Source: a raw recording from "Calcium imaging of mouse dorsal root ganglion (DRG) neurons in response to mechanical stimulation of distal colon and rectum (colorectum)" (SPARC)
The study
The authors keep ganglia connected to the colorectum ex vivo in warm Krebs solution, stimulate the gut mechanically and then chemically, and image the ganglia to learn which sensory neurons respond and where they lie. Recordings were collected across spinal levels (T12 to S1) and animals.

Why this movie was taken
It is one of many. It shows the S1 ganglion of one saline-group mouse during graded colorectal distension (15 to 60 mmHg, read from the file name). "Lyr2" probably means a second focal layer. VGLUT2 sensory neurons express GCaMP6f (brighter when calcium rises); widefield. Only a small share of a ganglion's neurons serve the colon. Left: fluorescence, reduced in size. Right: the aligned field, showing each spot's rise over its baseline relative to its surroundings (black none, white 7%), lightly smoothed in space and time. It hides whole-field changes; movement, focus shifts or debris can light it up, and dust may give rings or crescents. One frame in 7 of 1225 was kept (175), so brief events can be missed. Stimulus onset, scale and frame times are unknown; complete recordings of this series last about 30 to 35 s.

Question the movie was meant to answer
Do any neurons in this ganglion change their calcium signal during colorectal distension, and if so which, where and when?

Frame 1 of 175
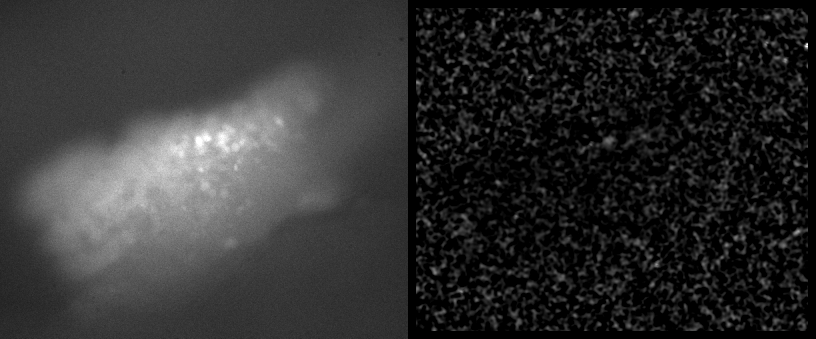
The S1 ganglion houses the cell bodies of sensory neurons, each sending one axon branch to the periphery and another to the spinal cord. At this level, some supply the distal colon and rectum through the pelvic nerve. When the gut wall stretches, mechanosensitive endings depolarise and fire. Spikes that reach the soma open voltage-gated calcium channels, and calcium binding makes GCaMP6f brighter. Fluorescence then decays over roughly a second as calcium is pumped out or stored, so it follows firing with a lag. Stepping pressure from 15 to 60 mmHg should probe which neurons respond and at what threshold; in other studies, pelvic afferents include many low-threshold stretch receptors.

The ganglion now looks near rest. A cluster of bright, rounded somata lies close to one long edge, amid dimmer cells and diffuse glow from out-of-focus tissue. Brightness alone does not mark these cells as active, because reporter level, depth and resting calcium also set it. The change map is mostly noise, inside and outside the ganglion, with one faint soft patch over the bright cluster. That could be slightly raised calcium in a cell there, or early bleaching or a small focus shift; a single frame cannot separate them. No neuron can yet be called a responder.

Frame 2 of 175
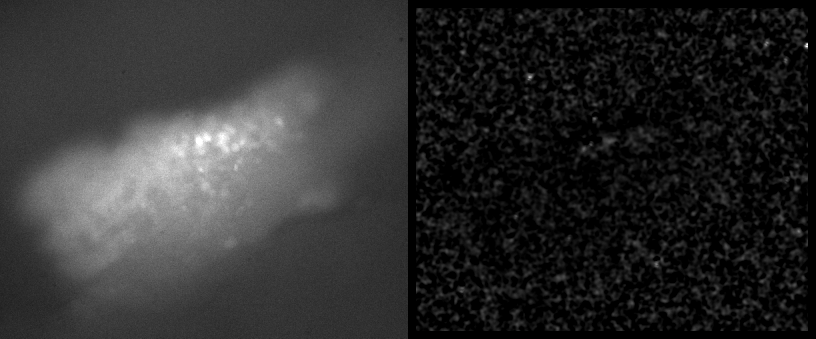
The ganglion still looks near rest, and no soma shows a calcium rise that stands clear of the background. The bright somata keep the same arrangement and nearly the same brightness. The soft patch over them persists, faint and slightly more spread along the cluster, so it is probably not pure noise. It has not grown, though, as it should if a neuron had begun to fire repeatedly and calcium were building up in its soma.

A small displacement or focus change explains it at least as well, because bright cells beside dim ones turn slight motion into apparent signal. The sharper specks outside the ganglion fall near dust and cannot be neurons; they hint at a slight shift between tissue and camera. Either the distension has not begun or it has not yet recruited any neuron visible at this focus. If the recording has the usual length, only about 0.2 s has passed.

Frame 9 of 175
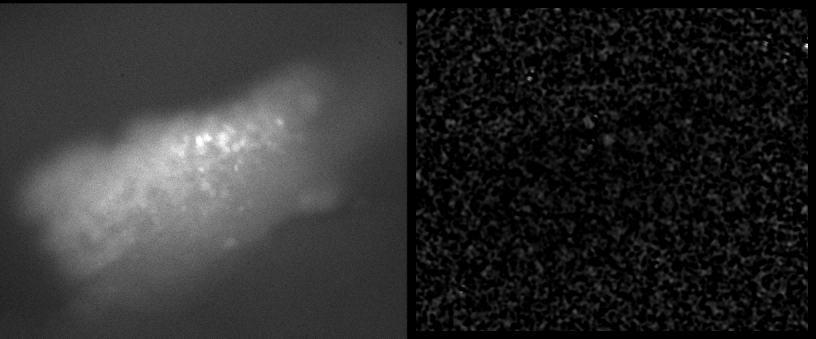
The ganglion is probably being tugged as the first pressure step begins. It sits still to about frame 7, then slides in one direction by roughly a quarter of a soma's width by frame 9, splitting the specks outside the tissue into pairs in the aligned map. Stretch of the attached gut pulling on the nerve is the likeliest cause, although one slide alone cannot prove it.

Along the bright cluster no soma shows a convincing calcium rise. The diffuse signal there fades, leaving one faint, cell-sized patch over its brightest somata. That patch neither builds nor decays clearly, so it does not look like a neuron accumulating calcium during a spike train.

By frame 9 a second soft patch has appeared near the ganglion's edge, beside the cluster. It is about the size of a soma and could be the first calcium entry in one neuron, arriving a few tenths of a second after the slide began. Movement could also produce it, so the test is whether it outlasts the slide and then decays like a calcium signal.

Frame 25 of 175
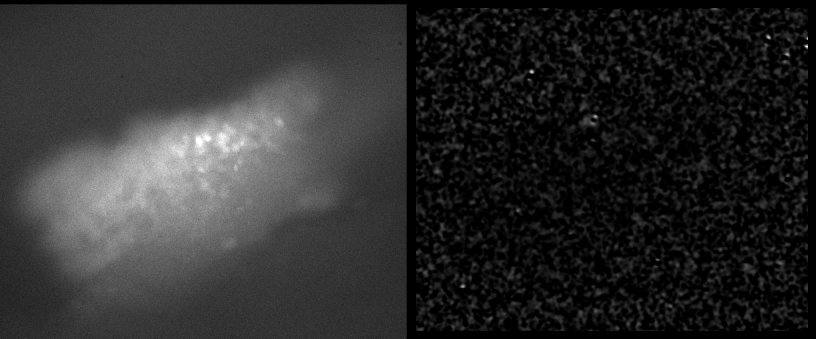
One neuron near the ganglion's long edge, beside the bright cluster, shows real calcium transients soon after the ganglion was pulled to a new position. Its soma-sized patch brightens from frame 9, peaks at 11, is weak by 14, rises higher at 17, then fades to a faint trace by 25. If the recording has the usual length, it falls to about a third in roughly a second. In this preparation a single action potential raises GCaMP6f by about 3% or more and the signal recovers in 1 to 2 s [PMC6513768]. This soma's rises of about 3 to 4% could therefore each be one spike or a few.

The ganglion stays displaced from about frame 10 to 25, as it would if gut pressure were held, and keeps this position while the soft patch rises and falls, so motion is a poor explanation. A small dark spot with bright rims on the patch's edge is probably dust.

The soma barely stands out in raw fluorescence, so resting brightness did not predict activity. The patch over the brightest somata fades without a transient. The first rise within a few tenths of a second of the slide suggests low-pressure distension, but spontaneous firing is not excluded.

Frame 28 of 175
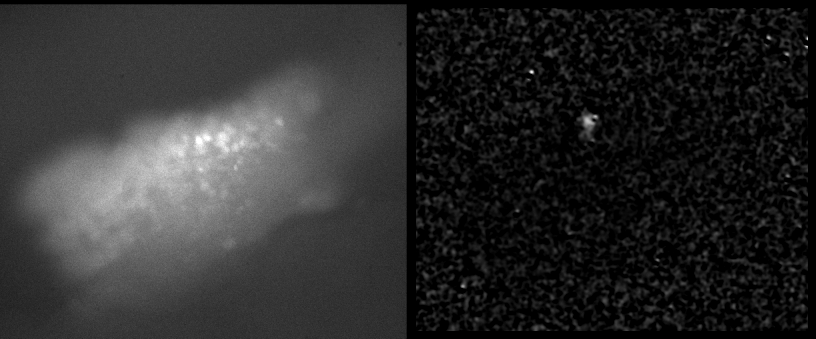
The neuron near the ganglion's long edge fires again while the ganglion is still held in its displaced position, and a second neuron beside it now probably joins in. The first soma's signal jumps from a faint trace at frame 25 to a clear rounded patch at 26, peaks at 27 and stays high at 28. A rise within a few tenths of a second, if the recording has the usual length, fits calcium entry during renewed spiking. This third transient, after those near frames 11 and 17, means one or a few spikes every one to two seconds, a low rate like that reported for colorectal afferents near threshold [PMC6513768].

A smaller patch emerges at 27 on the side facing the ganglion's interior and is clearer at 28. It is absent at 26 although the first soma is already bright, so simple glow from that soma is a poor explanation. A neighbouring neuron recruited slightly later is likelier, though calcium in the first cell's axon stem is possible. The tissue does not move, which argues against a motion effect.

If the displacement marks a held pressure step, the first cell fires through it and the second begins late in it.

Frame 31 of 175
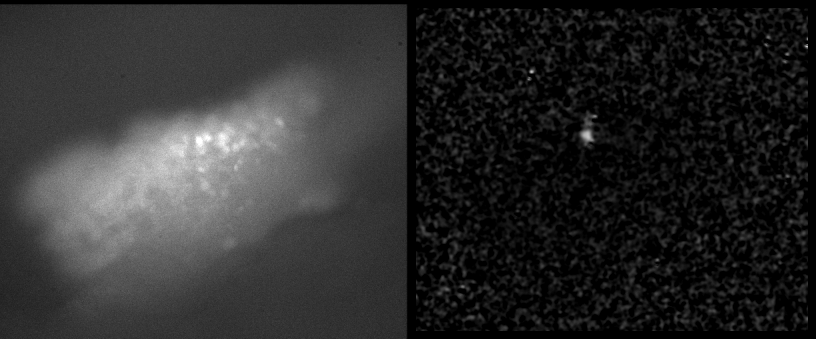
The second neuron is now clearly firing on its own: its calcium keeps climbing while the first neuron's falls. The first soma, high at frame 28, dims through 29 and 30 to a weak trace at 31. Its neighbour toward the ganglion's interior is still dimmer at 29, overtakes it at 30 and is a compact, soma-sized bright patch at 31. Opposite trends half a second apart, if the recording has the usual length, rule out shared glow and make calcium in the axon stem unlikely, since a stem should not keep brightening as its own soma decays.

The ganglion holds its displaced position, so motion does not explain this steady handover.

The first cell's fall is the ordinary decay after its last spikes. The second cell's calcium has climbed for nearly a second, much longer than one spike's rise, so several spikes are probably summing. Both may serve the same stretched gut region with different thresholds or adaptation, or be coupled through satellite glia, but both ideas are guesses. No other soma joins in.

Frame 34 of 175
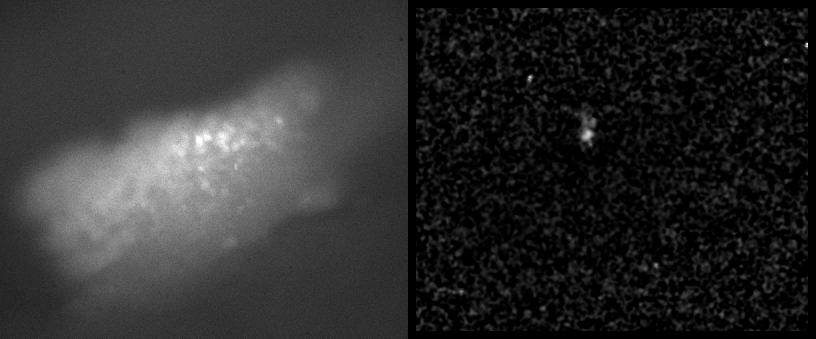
The ganglion springs most of the way back toward its starting position at frames 32 to 33, so the first pressure step has probably just been released. It had stayed displaced for about 24 frames; pressure steps in earlier work with this preparation lasted 5 s [PMC6513768], which fits if each kept frame spans about 0.2 s.

The second neuron reaches its calcium peak across this release: its soma brightens further at 32, holds at 33 and is slightly dimmer at 34. A brief plateau suggests that calcium entry from spikes matched clearance before firing slowed. Its rise began before the release, so the release did not start it.

The first soma, on the ganglion's edge side, stays weak through 32, then regains a broader, soft patch by 34. The tissue is nearly still from 33 to 34, so this small rise is more likely calcium than motion, though it comes just after the jump. If so, the cell can fire without a held stretch. Its return while its neighbour flattens suggests separate firing patterns rather than one shared signal. The bright cluster and the rest of the ganglion remain quiet.

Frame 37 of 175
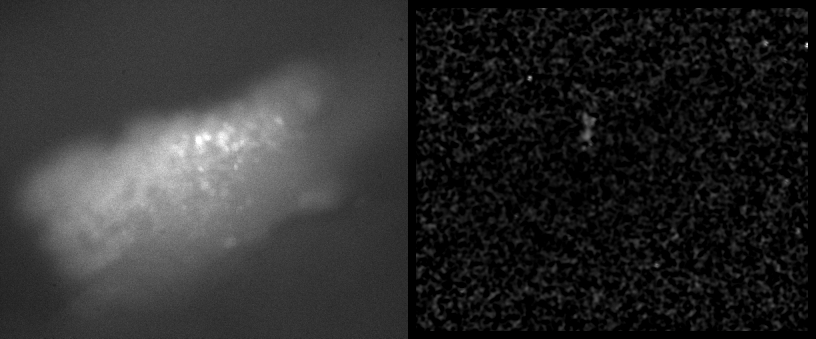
The second neuron has stopped firing or slowed sharply, and calcium clearance now outweighs entry. Its soma, the brightest spot at frame 34, dims at every step through 35, 36 and 37 to about half its former signal. If the recording has the usual length, that takes about half a second, a pace that fits GCaMP6f decay after firing stops.

The first neuron's fourth rise stays small: its soma peaks at 35 and softens by 37. It probably fired very few spikes. The two cells are now about equally weak, one through steep decay and the other through a low, brief rise, which again argues against one shared signal or a focus drift dimming both together. The ganglion stays in its relaxed position, so motion is not driving either change.

The gut is probably unloaded at this point, so the fading does not show adaptation to a held stretch. The release may have ended the second cell's firing, or its spikes may simply have stopped by chance. No other soma is recruited.

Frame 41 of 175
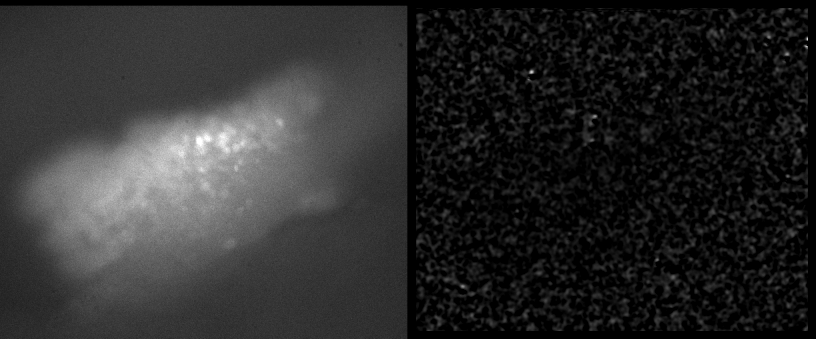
Both neurons have fallen nearly silent, and the gut is probably being distended a second time. The two somata fade together from frame 37 through 38 and 39, leaving only a faint smear along their position by 41, as pumps and stores clear the calcium left from their spikes. If the recording has the usual length, this takes about 0.8 s, in keeping with GCaMP6f decay without much new spiking. Most of the fall comes by 39, while the tissue is still steady, so movement does not explain it.

At 40 to 41 the ganglion slides abruptly, in the same direction as at frame 8 and further than before. Specks outside the tissue split, and small sharp points light up beside the fading somata; these are displaced dust rather than renewed firing, since they are much smaller than a soma.

A second, larger slide after a return to near the start is what a second, higher pressure step would do to a ganglion tethered to the gut. Neither neuron answers it at once, and no other neuron is recruited.

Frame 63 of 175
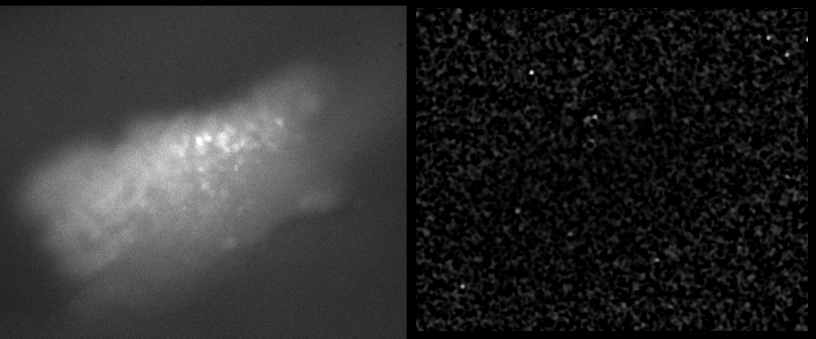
The first neuron, on the ganglion's edge side, fires alone during what is probably the second, higher pressure step. The ganglion holds its larger displacement throughout. About a second after this hold began, at frame 46, the soma starts to brighten; it peaks at 48, dips at 51, and reaches its highest level so far at 54. It then decays to a faint trace by 60 to 63. The peaks are a little over a second apart if the recording has the usual length, and each could be one spike or a few.

The second neuron shows no soma-sized rise at either peak, although the gut is probably stretched more than before. That makes it a poor candidate for a cell that encodes rising pressure, and weakens the idea of strong coupling through satellite glia. The sharp rims beside both somata persist as calcium rises and falls, supporting the dust reading.

The delay after the slide and the quiet spell at the end suggest loose rather than tight locking to stretch. Gut contractions are a less likely driver if the bath contained nifedipine, as in earlier work with this preparation [PMC6513768]. No further neuron is recruited.

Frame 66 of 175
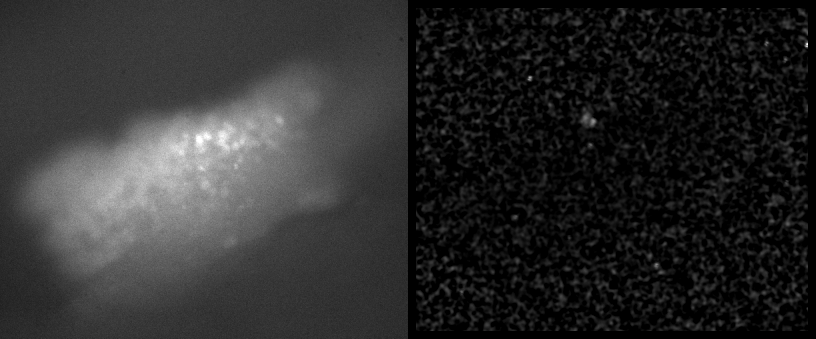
The ganglion springs back at frames 64 to 66, so the second pressure step has probably ended, and the first neuron may fire once as it does. Its soma, a faint trace at frames 63 and 64, becomes a soft, soma-sized patch at 65 and a slightly brighter one at 66. That rise takes about 0.3 to 0.4 s if the recording has the usual length, fast enough for calcium entry, but it coincides with the jump and is weaker evidence than the earlier transients.

The hold lasted about as long as the first one, and the return is again incomplete, as expected of tissue relaxing after a pull from the gut. As the tissue moves, the specks outside the ganglion fade or split, and the dark dust spot beside the soma gives way to a small bright point. A second dust spot nearby changes the same way without gaining a broad patch, so displaced dust explains the points better than the soft signal over the soma. The compact point should not be read as the second neuron firing again. No other soma responds.

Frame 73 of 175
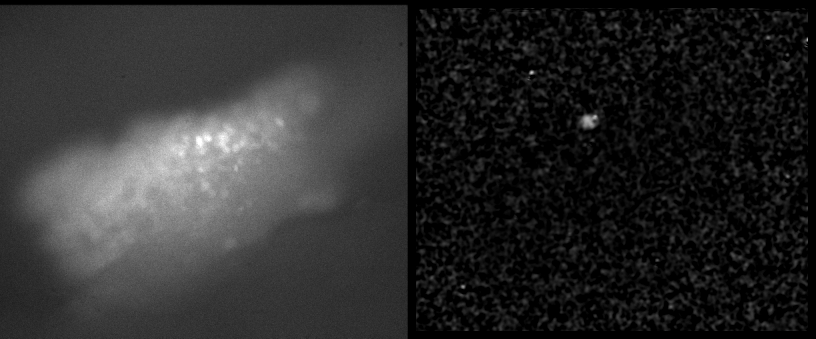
The neuron on the ganglion's edge side, most likely the first one, fires clearly while the gut is probably relaxed, just before a third stretch. Its soft patch fades from frame 66 to very little at 69. It returns by 70, is bright and compact at 71, peaks at 72 and is still high at 73. A rise within about half a second, if the recording has the usual length, fits calcium entry during one or more new spikes.

The ganglion lies still in its relaxed position from 68 to 72, so motion did not create this response. It slides again only at 73, in the same direction as the two earlier pulls. The spikes therefore came before this third slide and cannot be an answer to it. They also come well after the last release, so this cell does not need a held stretch in order to fire. Spontaneous firing, after-discharge from the previous step, or a small pressure change too weak to move the ganglion could each explain them.

The patch looks like one soma, but a small contribution from the second neuron cannot be excluded. No other soma is recruited.

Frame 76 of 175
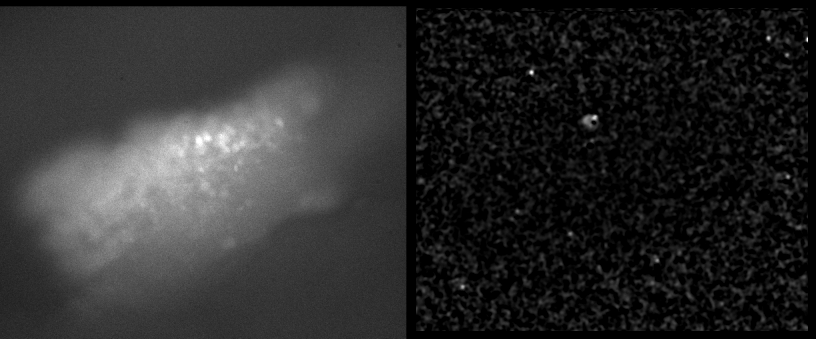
The first neuron's calcium decays from its latest spikes as the gut is probably stretched for the third time. Its patch dims from frame 73 through 75, then levels off at 76 and remains well above the noise. If the recording has the usual length, this spans about 0.5 s. The fall fits ordinary clearance, while the levelling at 76 suggests that new spikes are beginning to feed calcium back in.

Between 73 and 74 the ganglion completes its slide and then holds, further from its starting position than in either earlier hold. Outside specks sharpen and a dark spot with a bright rim reappears on the soma. That spot is probably dust and hides part of the cell, so some of the apparent loss is not calcium decay. The tissue then stays nearly still to 76 while the broad soma signal persists, which supports real activity.

The second neuron shows no separate rise, and no other soma is recruited, so this larger pull has brought in no new cell so far.

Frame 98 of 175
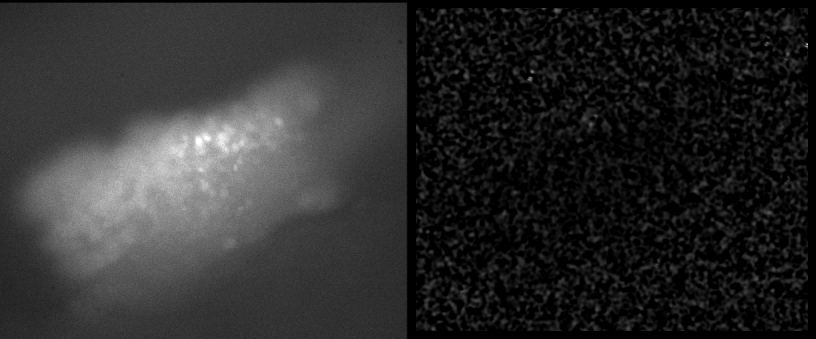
The first neuron fires twice more during what is probably the third pressure step, with a silence of about two seconds between. Its soma brightens again to a peak at frame 78, is still bright at 80 and falls to a faint trace by 83. Decay from the earlier transient alone would have dimmed it steadily, so new spikes raised calcium again.

The soma shows no clear patch at 87 or 90, then brightens across its whole width to a peak at 93 while the ganglion lies steady, which argues for calcium entry. It fades over the next second, if the recording has the usual length. At 97 to 98 the ganglion springs back, splitting and dimming the outside specks, so the third step has probably ended; the jump may exaggerate the last part of the fall.

The second neuron stays quiet, as the small persistent points beside it are dust, and no other soma joins. This hold displaced the ganglion more than the earlier two, yet the cell fired no more often, so its output does not follow pressure in a graded way.

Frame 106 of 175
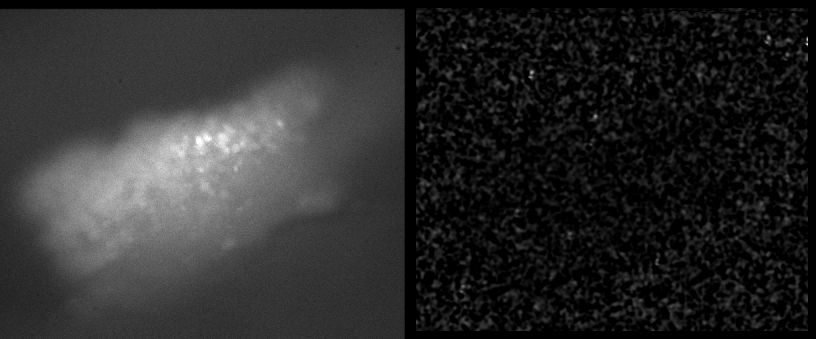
Both identified neurons are silent while the gut is probably relaxed, and a fourth stretch begins at the end of this interval. The last calcium in the first neuron's soma, near the ganglion's edge, sinks into the noise between frames 99 and 102, and the site stays dark through 105. If the recording has the usual length, the decay takes under a second, so any new firing was too sparse to raise calcium visibly at this focus. The cell showed rises in both earlier relaxed periods, so this silence is new, although it is short.

At 105 to 106 the ganglion slides abruptly, in the same direction as the three earlier pulls and further than any of them, which is what the highest pressure step should do. A small bright point appears near the first soma as the tissue jumps and specks outside the ganglion split. It lacks a broad, soma-wide patch, so displaced dust is likelier than renewed firing.

No neuron responds at the onset itself, and no other neuron is recruited.

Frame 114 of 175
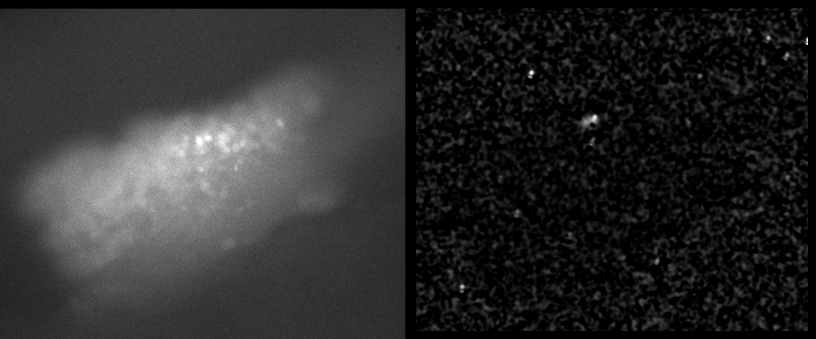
The neuron near the ganglion's edge, most likely the first one, breaks its silence about 1.2 s into what is probably the fourth and highest pressure step, if the recording has the usual length. Its soma shows no broad calcium signal from frame 106 through 111, then a soft patch at 112 that is clear at 113 and holds at 114. A rise within about 0.4 s fits calcium entering with one spike or a short train, and no clear decay is visible yet.

The small point seen at 106 stayed for about a second without any soma-wide rise, which marks it as dust. It now overlaps the active soma and looks brighter, so the sharpest part of the signal should not be read as a second cell. The ganglion holds its displaced position through the rise, so motion does not explain the broad patch.

The second step also began more than a second before this cell's first rise, so the delay is not new. A faster or larger onset would be expected if this cell encoded pressure, and neither is seen. No other soma is recruited.

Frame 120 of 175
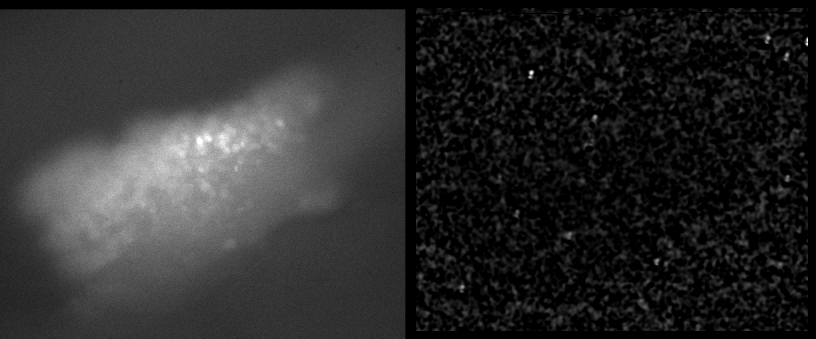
The first neuron clears calcium from its soma without any visible sign of further spikes, although the gut is probably still held at its highest pressure. Its broad patch, clear at frame 114, is weaker at 115 and 116, a haze by 117 to 118, and close to the noise by 120. If the recording has the usual length, it falls to about a third in just under a second, the same pace as its earlier decays, as expected of GCaMP6f after one spike or a short train. The even decay and similar size of these events suggest that the cell fires a few spikes at a time, however hard the gut is stretched.

The ganglion stays at its displaced position throughout, so motion does not explain the loss. The sharp point on the soma outlasts the calcium signal, which again marks it as dust.

A small spot becomes clearer from 116 in the ganglion's opposite half. It is speck-like and does not follow a transient-like course, so I would not call it a responder. The second neuron stays quiet.

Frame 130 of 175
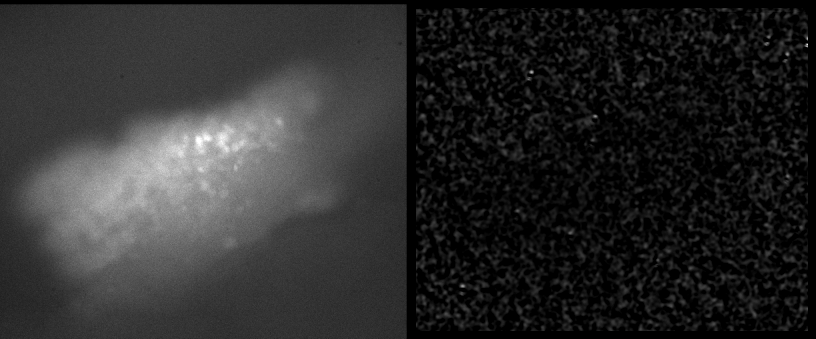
The first neuron, on the ganglion's edge side, fires once more before the fourth pressure step probably ends. Its soma is dark at frame 123, brightens at 124, peaks at 125 to 126 and is about a quarter weaker by 128. If the recording has the usual length, calcium rises within about 0.4 s and then decays at close to the cell's usual pace, which fits one spike or a short train. The ganglion holds its position through the rise and early decay, which excludes motion as their cause.

By 130 only a faint haze remains, but the ganglion has sprung back and specks everywhere have dimmed, so the drop overstates how fast calcium was cleared. The small spot in the opposite half dims with them, as dust should.

Four slides of growing size, each held for about 24 frames, now match the planned pressure staircase. The first neuron fired in all four holds, about three times in the first and twice in each of the others, so its response shows no grading with pressure. The second neuron stays quiet, and no new cell appeared at the higher steps.

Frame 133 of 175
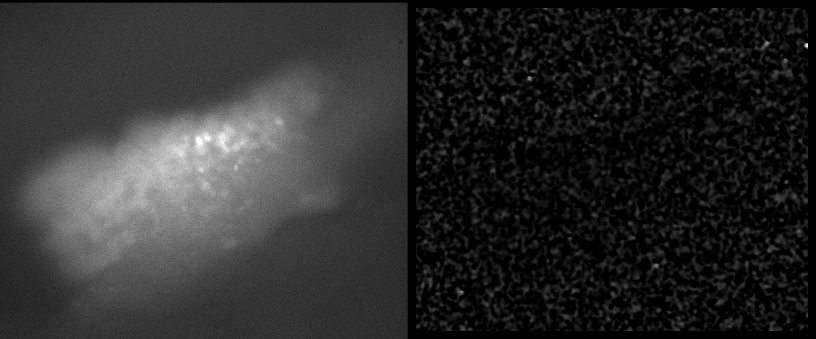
The first neuron has stopped firing visibly as the gut probably relaxes from its highest stretch. The faint haze left over its soma, near the ganglion's edge, at frame 130 sinks into the noise by about 133, and no new soma-wide patch follows. If the recording has the usual length, this takes about half a second, a plausible tail for GCaMP6f after the transient that peaked near 125.

The ganglion makes most of its return by 130 to 131 and creeps a little further to 133, slower at the end, as elastic tissue would when the pull from the gut is removed. The exact pace of decay is therefore unreliable, but the soma stays dark once the specks outside the ganglion have nearly settled, so the calcium rise has really ended and was not just hidden by the jump. A small new point just beyond the ganglion's opposite edge is too sharp, and wrongly placed, to be a neuron.

The second neuron stays quiet, so this release has not been followed by a rise in either cell so far.

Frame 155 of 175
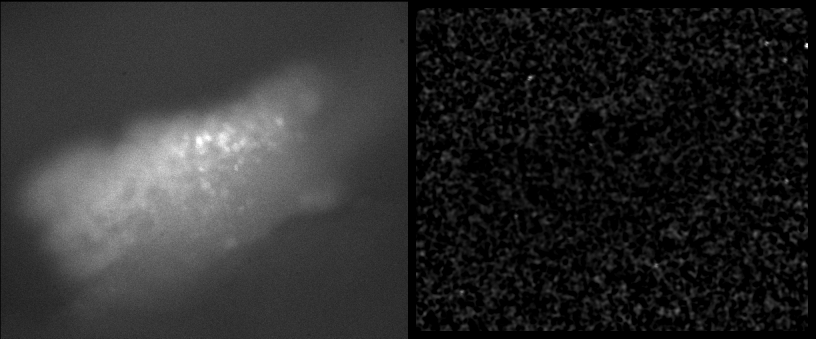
Both identified neurons stay silent while the ganglion rests near its starting position, and the first neuron enters its longest pause so far. No broad patch returns over its soma near the ganglion's edge from frame 133 to 155, about 4 s if the recording has the usual length. Its earlier silence from about 99 to 112 lasted little more than half as long. A transient like those near 72 or 125 would have left visible calcium, but a very small one could have been missed.

By 155 the site looks slightly darker than its surroundings, which fits calcium fully cleared to or below the reference level, though a small shift could do the same.

No further slide follows the fourth release, so the pressure steps have probably finished. Silence after the last step, like the silence before the first, supports a link between this cell's firing and distension. The link is loose, because the cell also fired between earlier steps, and chance spacing of spontaneous spikes is still possible. No other soma is recruited; the persistent small points remain dust-like.

